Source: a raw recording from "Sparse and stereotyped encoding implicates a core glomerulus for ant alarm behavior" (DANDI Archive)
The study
The authors image odour-evoked calcium responses in the antennal lobe, the brain's first smell centre, of living clonal raider ants (Ooceraea biroi). They ask how alarm pheromones are represented across its glomeruli, and how alike this is between individuals.

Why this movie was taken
It is one of many recordings, each with one odour (alarm pheromone, general odorant or paraffin oil control), made to compare odours and ants; it was not chosen for what it shows. A worker 91-98 days into adulthood expresses GCaMP6s in olfactory sensory neurons; their axons in a glomerulus brighten as calcium rises. The alarm pheromone 4-methyl-3-heptanol (12%) is given from 2.3 to 7.3 s. Right antennal lobe; up is lateral, right anterior, though the picture may be rotated or mirrored. Left panel: fluorescence, dim planes brightened, fixed contrast. Right panel: largest rise among planes over the first two volumes, black 0% or less to white +157%; falls are not shown. Forty volumes, about 1.2 s apart, 0 to 47.18 s; 0.385 µm per pixel. Maximum projection of 8 of 33 planes (35-140 µm deep), so depth is lost. Sideways shifts were corrected; remaining movement or depth drift can cause speckle, patches or bright edges. Bleaching was not corrected.

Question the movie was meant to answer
Does fluorescence in the antennal lobe change around the odour pulse, and if so where, when and for how long?

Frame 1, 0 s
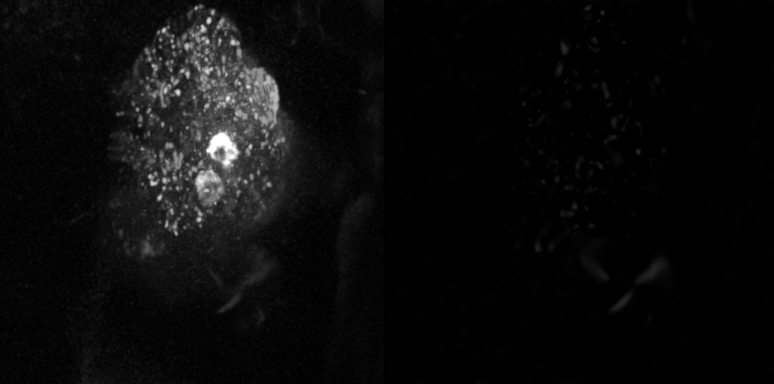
The antennal lobe is at rest, 2.3 s before the alarm pheromone arrives. Olfactory sensory neurons in the antenna send their axons here, where they end in glomeruli and synapse onto projection neurons and local interneurons. In insects generally, neurons sharing a receptor converge on the same glomerulus, so an odour becomes a spatial pattern of active glomeruli; other work counts about 500 in this ant and finds that only a small fraction respond to its alarm pheromones [PMC11265976]. When receptors bind odorant, the neurons spike, calcium enters their terminals and GCaMP6s brightens. The pulse of 4-methyl-3-heptanol therefore tests which sensory inputs detect this alarm signal, and for how long.

Resting brightness is very uneven. One glomerulus-sized ring with a dark core, 12-13 µm across, outshines the lobe, with a dimmer rounded neighbour beside it and another smooth patch on the lobe's margin. These probably hold dense or strongly expressing axons, or higher resting calcium; one frame cannot separate these. The many small puncta, only a few micrometres wide, are too small to be whole glomeruli and may be axonal swellings or autofluorescent granules.

The change map shows only faint speckle and weak curved bands beyond the lobe, probably noise and slight tissue movement. This volume is itself half of the baseline, so the quiet map is weak evidence that the sensory axons are silent.

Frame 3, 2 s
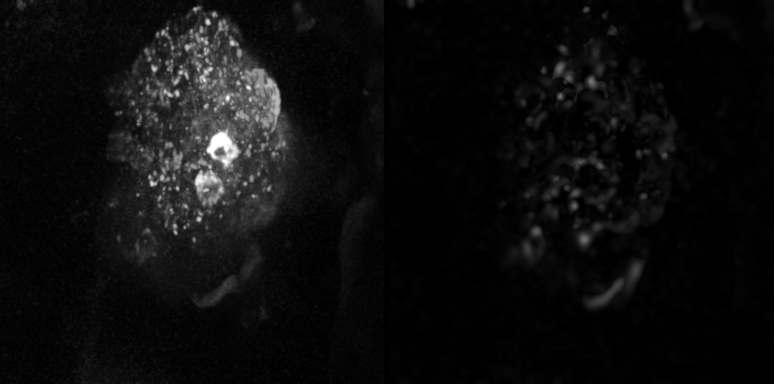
The sensory axons show no convincing odour response yet, although this volume, starting near 2.4 s, is the first recorded with the pheromone on. The odour still has to reach the antenna, bind receptors and drive spikes before calcium builds up in the terminals, and GCaMP6s adds its own lag, so a weak start could be missed here.

The change map does fill with patches across the lobe, but they are small and scattered, many following puncta or curved edges rather than filling a glomerulus. Part of that step is simply that this is the first volume outside the baseline. The faint curved tissue beyond the lobe also changes shape and appears in the map, having already shifted before the odour. Brain movement, probably in depth, explains this better than calcium; a few rounder spots at the lobe's end nearest that tissue remain ambiguous. The brightest glomerulus shows no clear rise.

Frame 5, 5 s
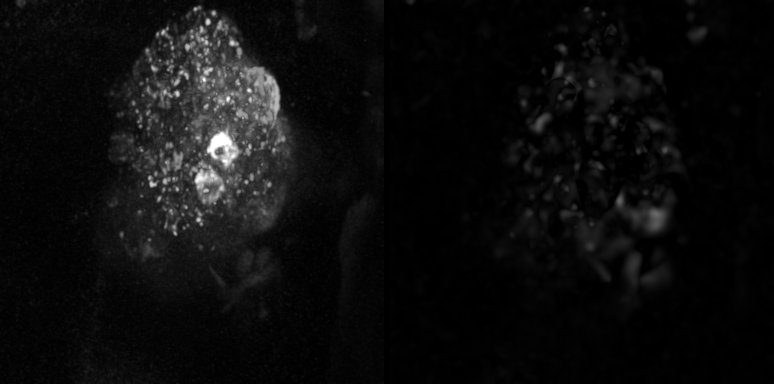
No sensory input is clearly responding yet, about 2.5 s into the pulse. A rounded, roughly glomerulus-sized patch on the lobe's margin, toward the moving tissue, appears weakly at 4 s and is stronger and broader at 5 s. A fainter diffuse rise also persists over both volumes in the opposite half of the lobe. Smooth rises that build like this could be calcium accumulating in axon terminals as receptor neurons keep firing, reported with GCaMP6s's lag.

Movement is the likelier cause of the marginal patch. The tissue just beyond it has changed from a curved band to a branched shape, and patches now extend from the lobe into it, so a shift in depth could bring brighter material into view. A narrow patch only a few micrometres wide, between the dimmer bright glomerulus and this margin, is also new at 5 s and is too small to call.

The rounder spots left ambiguous at 2 s have faded while odour is still on, so they were probably movement. The brightest glomerulus and its neighbour show no clear rise; most of the lobe still shows only scattered speckle.

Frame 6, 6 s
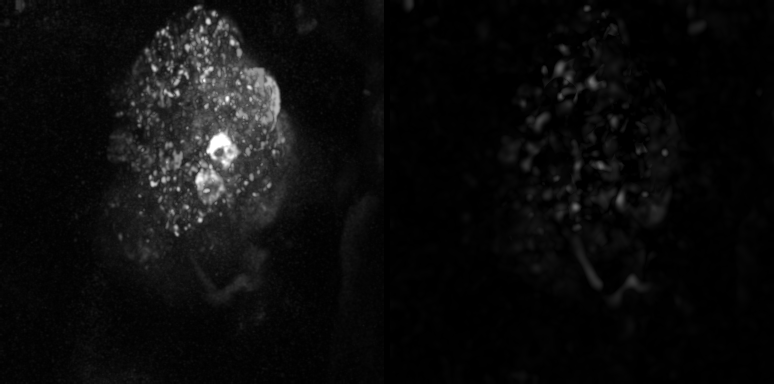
The possible sensory response on the lobe's margin has not held up, although the pheromone is still on. That patch has collapsed to a faint remnant within one volume, and the diffuse rise in the opposite half has weakened. Receptor neurons that kept firing should hold calcium up in their terminals. Adaptation or inhibition by local interneurons could cut it, but GCaMP6s itself clears slowly, so such a steep drop is hard to explain by calcium alone.

The branched tissue beyond the lobe has become a thin V-shaped strand over the same interval, so the brain has probably shifted again in depth. Movement therefore probably made most of that marginal patch, though a small real response in its remnant is not excluded. The narrow patch between the dimmer bright glomerulus and the margin is unchanged through this shift, but remains too small to call a glomerulus.

The brightest glomerulus and its neighbour show no rise. The persisting patches elsewhere are small and scattered, with none filling a glomerulus.

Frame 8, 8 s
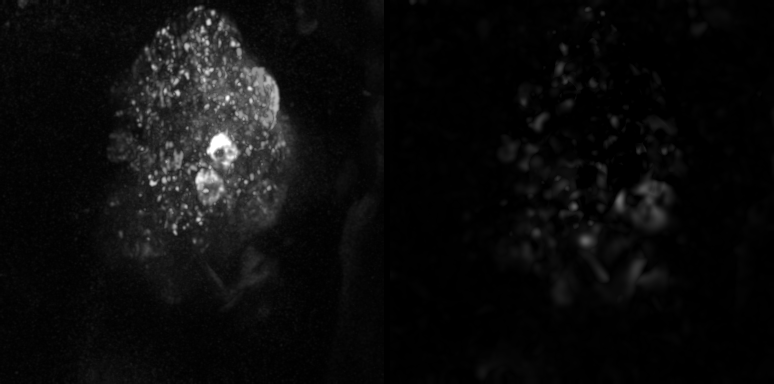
Sensory axons in one compartment on the lobe's margin are probably beginning to carry raised calcium. Where only a faint remnant lay at 6 s, two adjoining rounded compartments, each about glomerulus-sized, brighten at 7 s and are fuller and clearer at 8 s. The one nearer the brightest glomerulus is the better candidate: it had shown only a weak rise, which about triples between 6 and 8 s, and the same patch of lobe also looks brighter in raw fluorescence. The farther one, an oval, already lit at 5 s with the strand branched, faded at 6 s, and strengthens now as the strand goes from a broad U to a split shape, so tissue position may account for much of it.

The start falls at about the end of the pulse at 7.3 s. That need not be an offset response: in recordings of other ants given this odour or a related alarm alcohol, the clearest compartments also first brighten at about 7-8 s. The odour probably takes several seconds to reach the antenna and raise calcium enough to see.

A smaller round spot near the strand also lasts both volumes, but it was already as bright at 2 s, so it is probably movement. The brightest glomerulus and its neighbour still show no clear rise.

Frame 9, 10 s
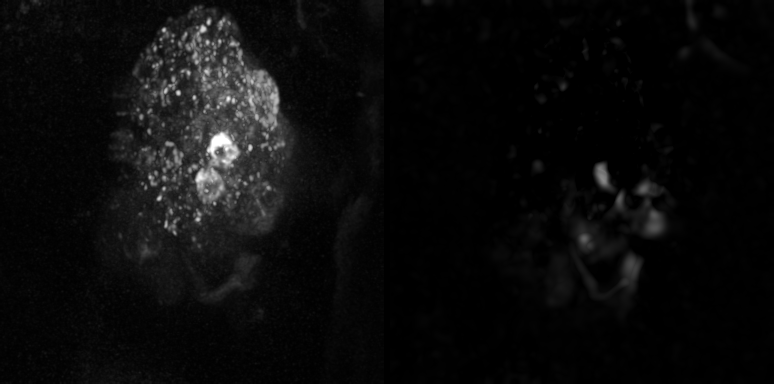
Sensory axons at a second site may now be responding, about 2.5 s after the odour valve closed. A strong crescent has appeared on the dimmer bright glomerulus's side facing the brightest one, with a peak rise above 80%. It covers roughly 6 by 11 µm, comparable with compartments that brighten in other ants given alarm alcohols, which first do so at about 7-10 s. It does not fill either glomerulus, but both pictures flatten depth, so it could be a small glomerulus lying above or below, or part of the dimmer one. A sideways slip of the bright border does not explain it, since neither glomerulus has moved by more than about 0.2 µm.

A depth shift remains the main rival. In this same volume the puncta across the lobe change more than in the preceding ones, the strand becomes a V joined at its base, and another strand emerges far outside the lobe. One volume cannot separate these.

At the marginal site the compartment nearer the brightest glomerulus has narrowed to a wedge but keeps its strength, with a dark gap between it and its partner. The oval is bright and compact, and may still follow tissue position. The small round spot near the strand lasts a third volume. Speckle across the rest of the lobe has largely faded, so no widespread input is evident.

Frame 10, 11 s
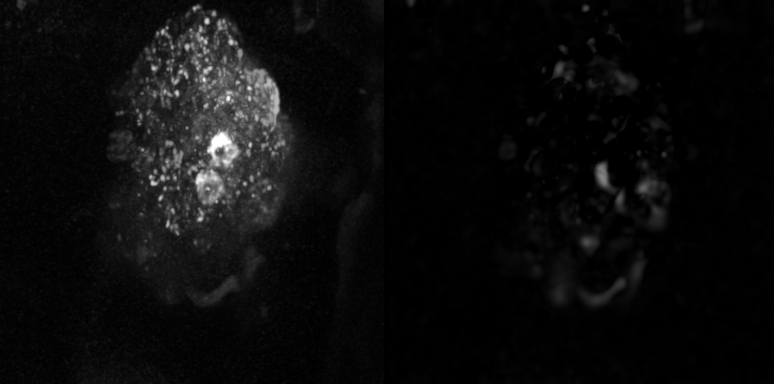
Sensory axons at two sites still appear to carry raised calcium about 4 s after the pheromone ended. The crescent on the dimmer bright glomerulus keeps its place, size and nearly its full strength. Meanwhile the strand beyond the lobe has gone from a V to a shallow U, and the puncta have largely regained the pattern they had before the crescent appeared. A depth shift that made the crescent should have undone it on the way back, so calcium lingering in terminals now explains it better than a displaced border. GCaMP6s's slow unbinding and lingering odorant could both prolong it.

At the marginal site the compartment nearer the brightest glomerulus has kept its brightness and spread slightly, which also fits lingering calcium. The oval farther out has dimmed and narrowed with the change of strand shape, and that part of the lobe looks duller in raw fluorescence, so movement probably shaped it.

Scattered speckle has returned across the lobe with the movement. A diffuse patch toward the opposite end is new, but one volume is not evidence of a late response. The small spot near the strand persists, blurred into one wedge.

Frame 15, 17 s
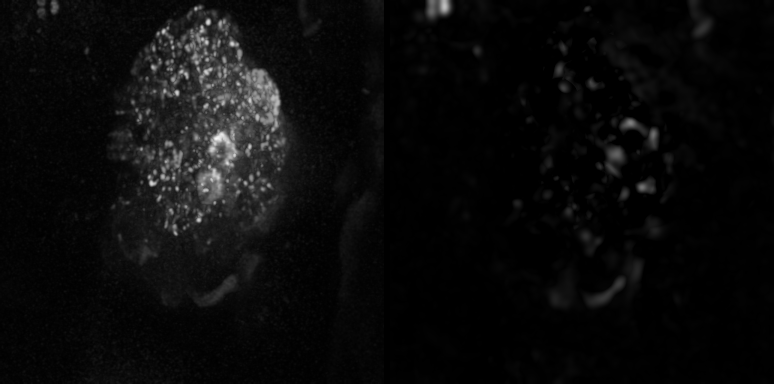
Sensory axons at the crescent, and more weakly at the inner marginal compartment, probably hold raised calcium until at least 16 s, about 8 s after the odour ended. At 12 s the lobe's puncta match their arrangement at 7 s closely, yet the crescent, absent then, is strong now. It stays at the same place through several strand shapes up to 16 s, so tissue position alone does not explain it. The inner compartment declines only modestly. In other ants given alarm alcohols, responding compartments also stay bright for many seconds, which fits slow calcium clearance, slow GCaMP6s decay or lingering odorant.

The oval fades at 12 s and is essentially gone by 13 s. It does not return when the strand resumes its 11 s shape at 16 s, so a small calcium component is possible, but its brightness at 5 s before the other sites still favours movement. The small spot near the strand vanishes at 13 s and returns with the U, so it was probably movement.

The diffuse patch toward the lobe's opposite end also lasts through 16 s, a weaker third candidate. At 17 s the brain apparently shifts more strongly: the brightest glomerulus dims and loses its clear ring, bright objects enter far outside the lobe, and the crescent and diffuse patch give way to a rounded patch and new arcs. A new depth explains that better than late odour activity.

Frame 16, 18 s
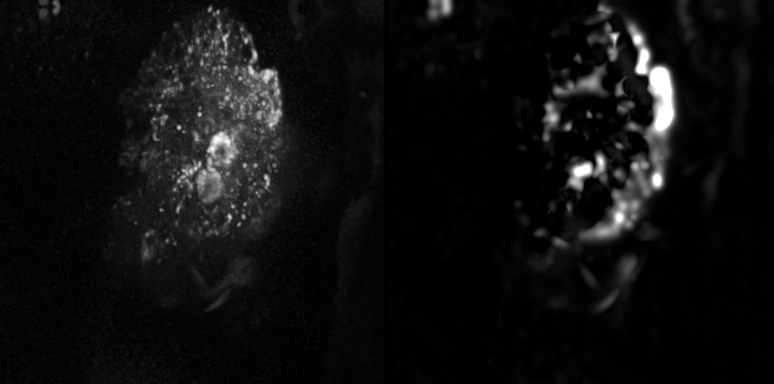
The whole lobe has probably been displaced and deformed, about 11 s after the odour ended; this is not a large late calcium response. The strongest apparent rise forms a thin, nearly continuous rim down one side of the lobe, including the outer edge of the smooth marginal patch, and no glomerulus fills evenly. Sensory axons sharing a receptor should brighten within their own glomerulus, not along the outline of many. A bright lobe edge moving into what was dark surrounding tissue would produce this rim.

The raw fluorescence agrees: many puncta across the interior and opposite side disappear or dim, while the brightest glomerulus regains its ring and dark core. Different planes have therefore probably come into view. Muscle contraction or fluid pumping in the living ant could cause this, but neither is visible.

The rounded patch and arcs of 17 s have gone, supporting movement there too. The marginal candidate response cannot be judged in this volume.

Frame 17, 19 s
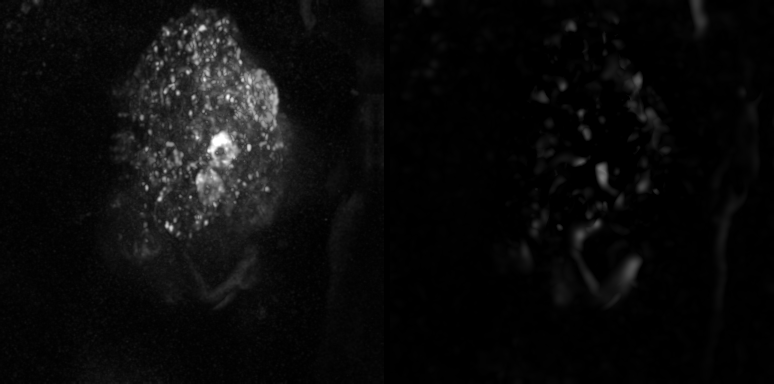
The antennal lobe has sprung back much of the way toward its earlier position, showing that the 18 s event was displacement rather than sensory activity. Within one volume the intense rim disappears, puncta reappear across the interior and far side, and the smooth marginal patch regains its rounded outline. Calcium leaving terminals along a whole lobe edge would not also restore these structures, and GCaMP6s would probably not clear so large a signal so completely in about 1.2 s. A brief muscle contraction or fluid pulse followed by elastic recoil is plausible, though its source is not visible.

With the tissue back, the crescent on the dimmer bright glomerulus reappears at the same spot, 12 s after the pulse. It again fills neither bright glomerulus, but its return after such a large displacement fits calcium still raised in a fixed set of axons. The marginal compartments stay weak and the oval is absent. The V-shaped strand and another far outside the lobe show that realignment is incomplete, so small or weak signals cannot be judged here.

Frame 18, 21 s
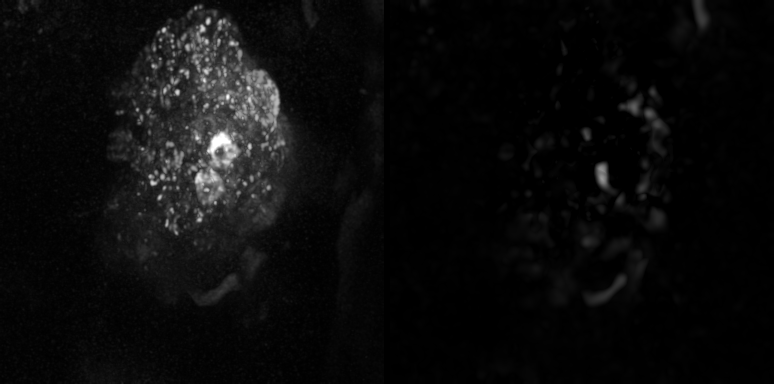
The antennal lobe settles further after its displacement, and the candidate response at the crescent is still as strong as before it, about 13 s after the odour ended. The crescent on the dimmer bright glomerulus brightens slightly to a peak rise of about 90%, with the same shape and place it had at 16 s. The lobe's puncta now closely resemble their arrangement at 16 s, so similar tissue is in view. Calcium kept up in these terminals, by lingering odorant or slow clearance, fits this best; a lasting local deformation of the tissue is not excluded.

Speckle thins across most of the lobe and the distant strand disappears from the change map, as expected if much of the tissue is nearing its baseline position. Settling is incomplete: the V-shaped strand has become a single shallow arc, and some interior puncta have dimmed.

Irregular patches remain along the lobe margin beside and below the smooth marginal patch, following its edge. A faint rounded patch at the oval's old site is newly distinct, but one dim volume during movement is not evidence of a late response.

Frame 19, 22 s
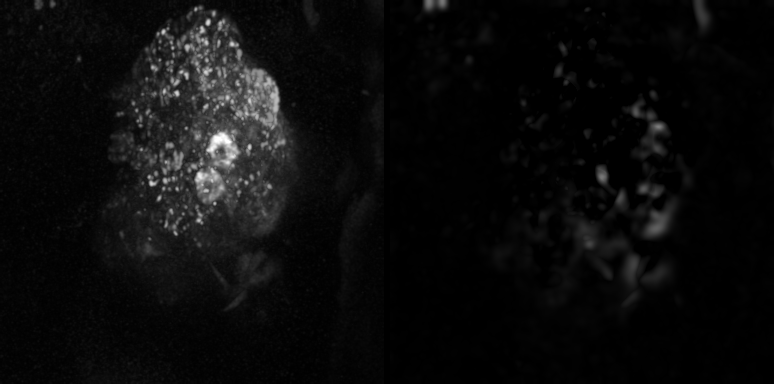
The lobe is moving again about 15 s after the odour ended, so its sensory axons cannot be read cleanly. The strand beyond the lobe has broken from one shallow arc into several diverging strands, and bright objects have entered far outside the lobe, as they did at 17 s.

The faint rounded patch noted at 21 s has grown into a broad band at the oval's site, and raw fluorescence there is brighter too. Renewed calcium in those axon terminals could do this, but the strand's branched shape resembles that at 5 s, when the same site was also bright, and no odour is present now. Tissue entering from another depth is therefore likelier, which weakens the oval's claim as a response.

The crescent on the dimmer bright glomerulus has shrunk by nearly half and dimmed but stays in place, while both bright glomeruli now look like more even rings with darker cores. Calcium may be starting to clear there, but a different section through the same tissue could also shrink it, and this volume cannot separate the two.

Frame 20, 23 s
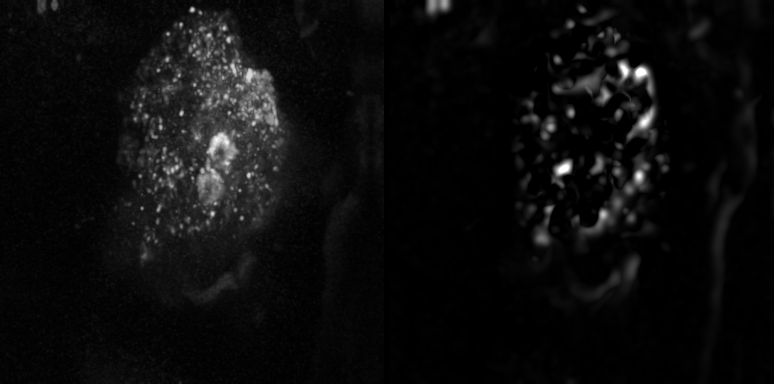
The antennal lobe has probably been displaced again, about 16 s after the odour ended and 5 s after the 18 s event. Apparent rises erupt within one volume along the outer edge of the smooth marginal patch and as scattered spots and arcs through the lobe, rather than filling glomeruli. Sensory axons responding to an odour should not brighten along tissue outlines like this.

Raw fluorescence supports a different depth coming into view: the brightest glomerulus and its neighbour both dim, the marginal patch turns from smooth to grainy, and the interior puncta are rearranged. The diverging strands beyond the lobe become one curved band, and a long strand appears far outside it. The broad edge band of 22 s has broken into beads, which strengthens the movement reading there.

Two large shifts suggest recurring movement, perhaps muscle contraction or haemolymph pumping, but two events cannot establish a rhythm. Late odour activity cannot be judged in this volume.

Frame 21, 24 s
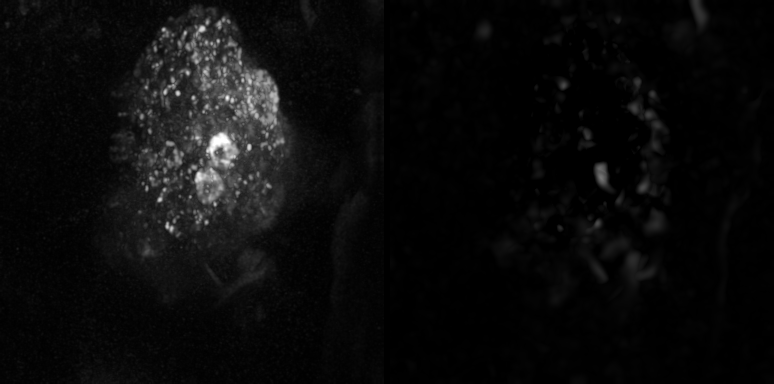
The antennal lobe has recoiled again, and the candidate response at the crescent is still visible about 17 s after the pulse. Within one volume the strong spots and edge signals of 23 s collapse, the brightest glomerulus regains its bright ring and dark core, its neighbour brightens, and the smooth marginal patch recovers its rounded outline. Raised calcium leaving the terminals would not restore structure across the lobe, so this supports reading 23 s as displacement. The same rapid recovery followed the 18 s event, so the tissue probably springs back elastically after a brief push, perhaps from muscle or haemolymph, though neither is visible.

Recovery is incomplete: the band beyond the lobe is now two separate strands, and faint spots still follow the lobe margin. The crescent returns along the dimmer bright glomerulus's edge at its earlier position, somewhat weaker than at 21 s. Sensory axons whose calcium is slowly falling would give this; a lasting local offset of the tissue remains possible. No new site responds convincingly.

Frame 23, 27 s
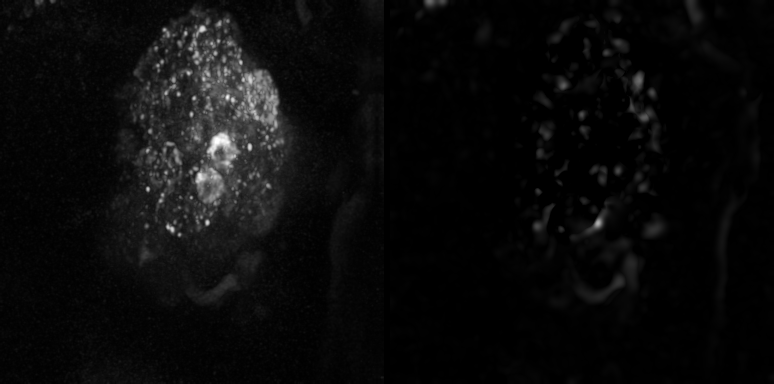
The candidate response at the crescent drops during this interval, about 18-19 s after the odour ended. Its peak rise falls from about 70% at 24 s to 40% at 25 s and 30% at 27 s, and its area shrinks as well. Calcium clearing from the terminals could contribute, but the loss at 25 s is abrupt, so a small change in the section through this site probably does too, even though the strands beyond the lobe barely move then.

By 27 s the lobe has shifted again. The strands have merged into a broad U, the interior puncta are rearranged, and speckle spreads through the lobe, as expected if a slightly different depth is in view. The strongest new rise is a thin, curved streak along the lobe's end nearest the strand. Active terminals should fill a glomerulus, so tissue shifting at this edge is likelier. A faint rounded patch on the nearby margin fades at 25 s and returns at 27 s, too inconsistent for sustained calcium.

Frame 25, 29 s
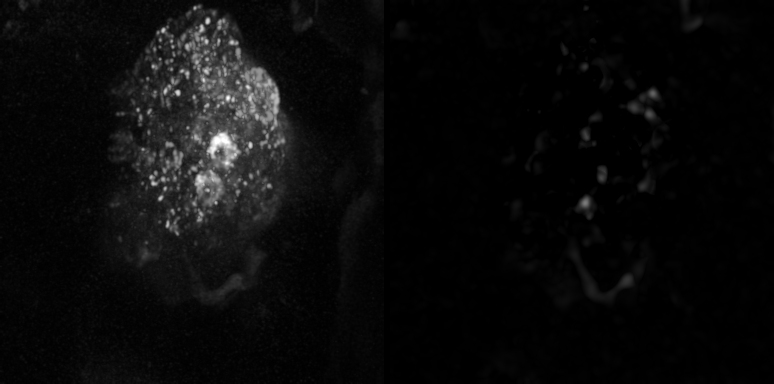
The antennal lobe settles again by 29 s, about 22 s after the odour ended, and no new sensory response appears. The strand beyond the lobe splits into diverging pieces at 28 s and rejoins as a shallow V at 29 s. Over the same interval the streak at the lobe's end is lost within one volume, the rounded margin patch becomes a hook and then disappears, and speckle thins. The brightest glomerulus regains a clear ring and the smooth marginal patch a sharper outline, as expected if the tissue is returning near its earlier depth.

On the dimmer neighbour's side facing the brightest glomerulus, the crescent recovers to an oval with a peak rise of about 60% at 28 s, then shrinks to a small remnant at 29 s. The 27 s loss was therefore partly the tissue shift. By 29 s the lobe's puncta again resemble those of 16 s, yet the crescent is much smaller than it was then, which fits calcium that has slowly fallen in these axons. A new spot at that neighbour's opposite edge at 29 s does not fill the glomerulus, so a shifting border remains likelier there.

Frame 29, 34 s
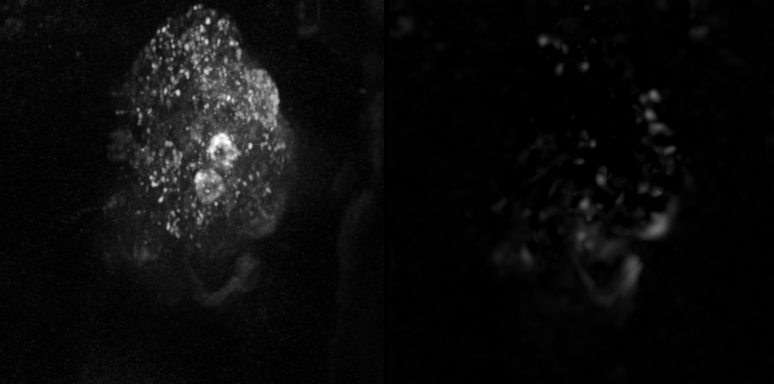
The end of the antennal lobe nearest the strand is shifting again, and by 34 s, about 27 s after the odour ended, its sensory axons still give no secure late response. The strand breaks apart at 30-31 s, rejoins as a shallow arc at 33 s and becomes a thicker-sided V at 34 s.

A patch on the nearby lobe margin appears faintly at 30-31 s, is almost lost at 33 s, then returns much stronger as a curved band, with raw fluorescence brighter there too. Calcium in terminals could brighten it, and the strand's similar V at 29 s came without it, so strand shape alone does not explain the patch. But diffuse rises and thin arcs appear around it in the same volume, favouring tissue entering from another depth.

The spot at the dimmer neighbour's far edge persists throughout, whereas the crescent fades and returns. That makes the spot steadier than I expected, but it never fills the glomerulus, so a lasting border offset remains likelier.

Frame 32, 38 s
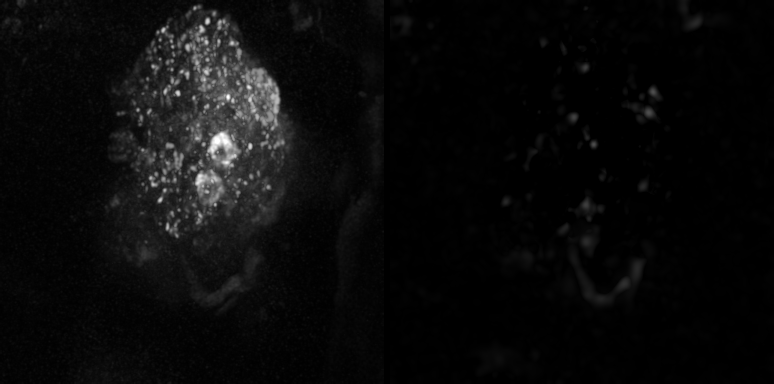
The end of the antennal lobe nearest the strand settles again by 38 s, about 30 s after the odour ended, and its sensory axons show no new sustained response. The curved patch on the margin dims a little at 35 s, is weak by 36 s and is gone by 38 s, with raw fluorescence there duller too. This stepwise fade is slower than the one-volume collapses after the 18 and 23 s displacements, so calcium clearing from a few terminals, perhaps after spontaneous firing, remains possible. But the diffuse rises around it fade as well, while the strand splits and rejoins as a rounded V, so tissue relaxing back in depth is still likelier.

The crescent dims, returns briefly at 36 s at about a quarter of its 16 s area, and nearly vanishes by 38 s. Its flicker from volume to volume probably reflects the moving tissue, but the overall decline since about 21 s fits calcium clearing from those axons. The spot at the dimmer neighbour's far edge persists but still does not fill that glomerulus, consistent with a lasting border offset.

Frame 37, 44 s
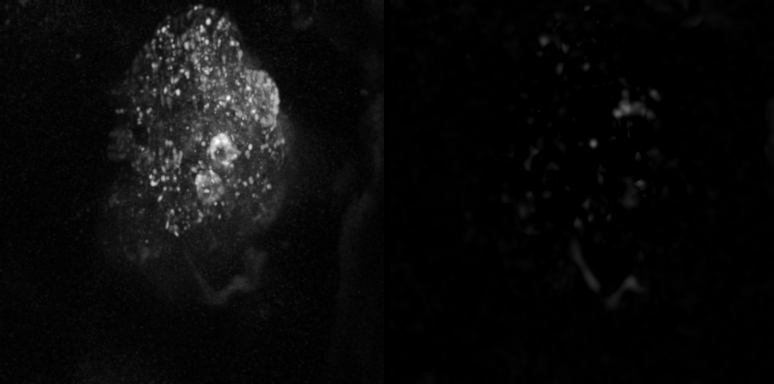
The antennal lobe appears to be switching between two nearby positions, and the earlier candidate response has faded, about 32-36 s after the pulse. At 39 s the lobe's puncta match their 16 s arrangement closely, yet the strong crescent of 16 s is reduced to a faint trace. The same tissue in view with the signal nearly gone is what calcium clearing from those sensory axons would produce, and it weakens a fixed border offset as the cause.

The strand beyond the lobe is a broad U at 39 and 41 s but a thin V at 40, 42 and 44 s. A diffuse rise beside the dimmer neighbour returns with the V and is lost at 41 s, when two stronger patches appear at the lobe's end for a single volume. Calcium would need to follow the strand closely, and GCaMP6s would probably clear more slowly, so depth shifts explain these better.

A beaded cluster at the inner border of the smooth marginal patch strengthens at 39 s and persists through both strand shapes, slightly dimmer by 44 s. So long after the odour, this may be spontaneous activity in a few axons, but the beads follow a border without filling the patch, so a small lasting tissue offset is likelier. It shows that persistence alone does not prove a response.

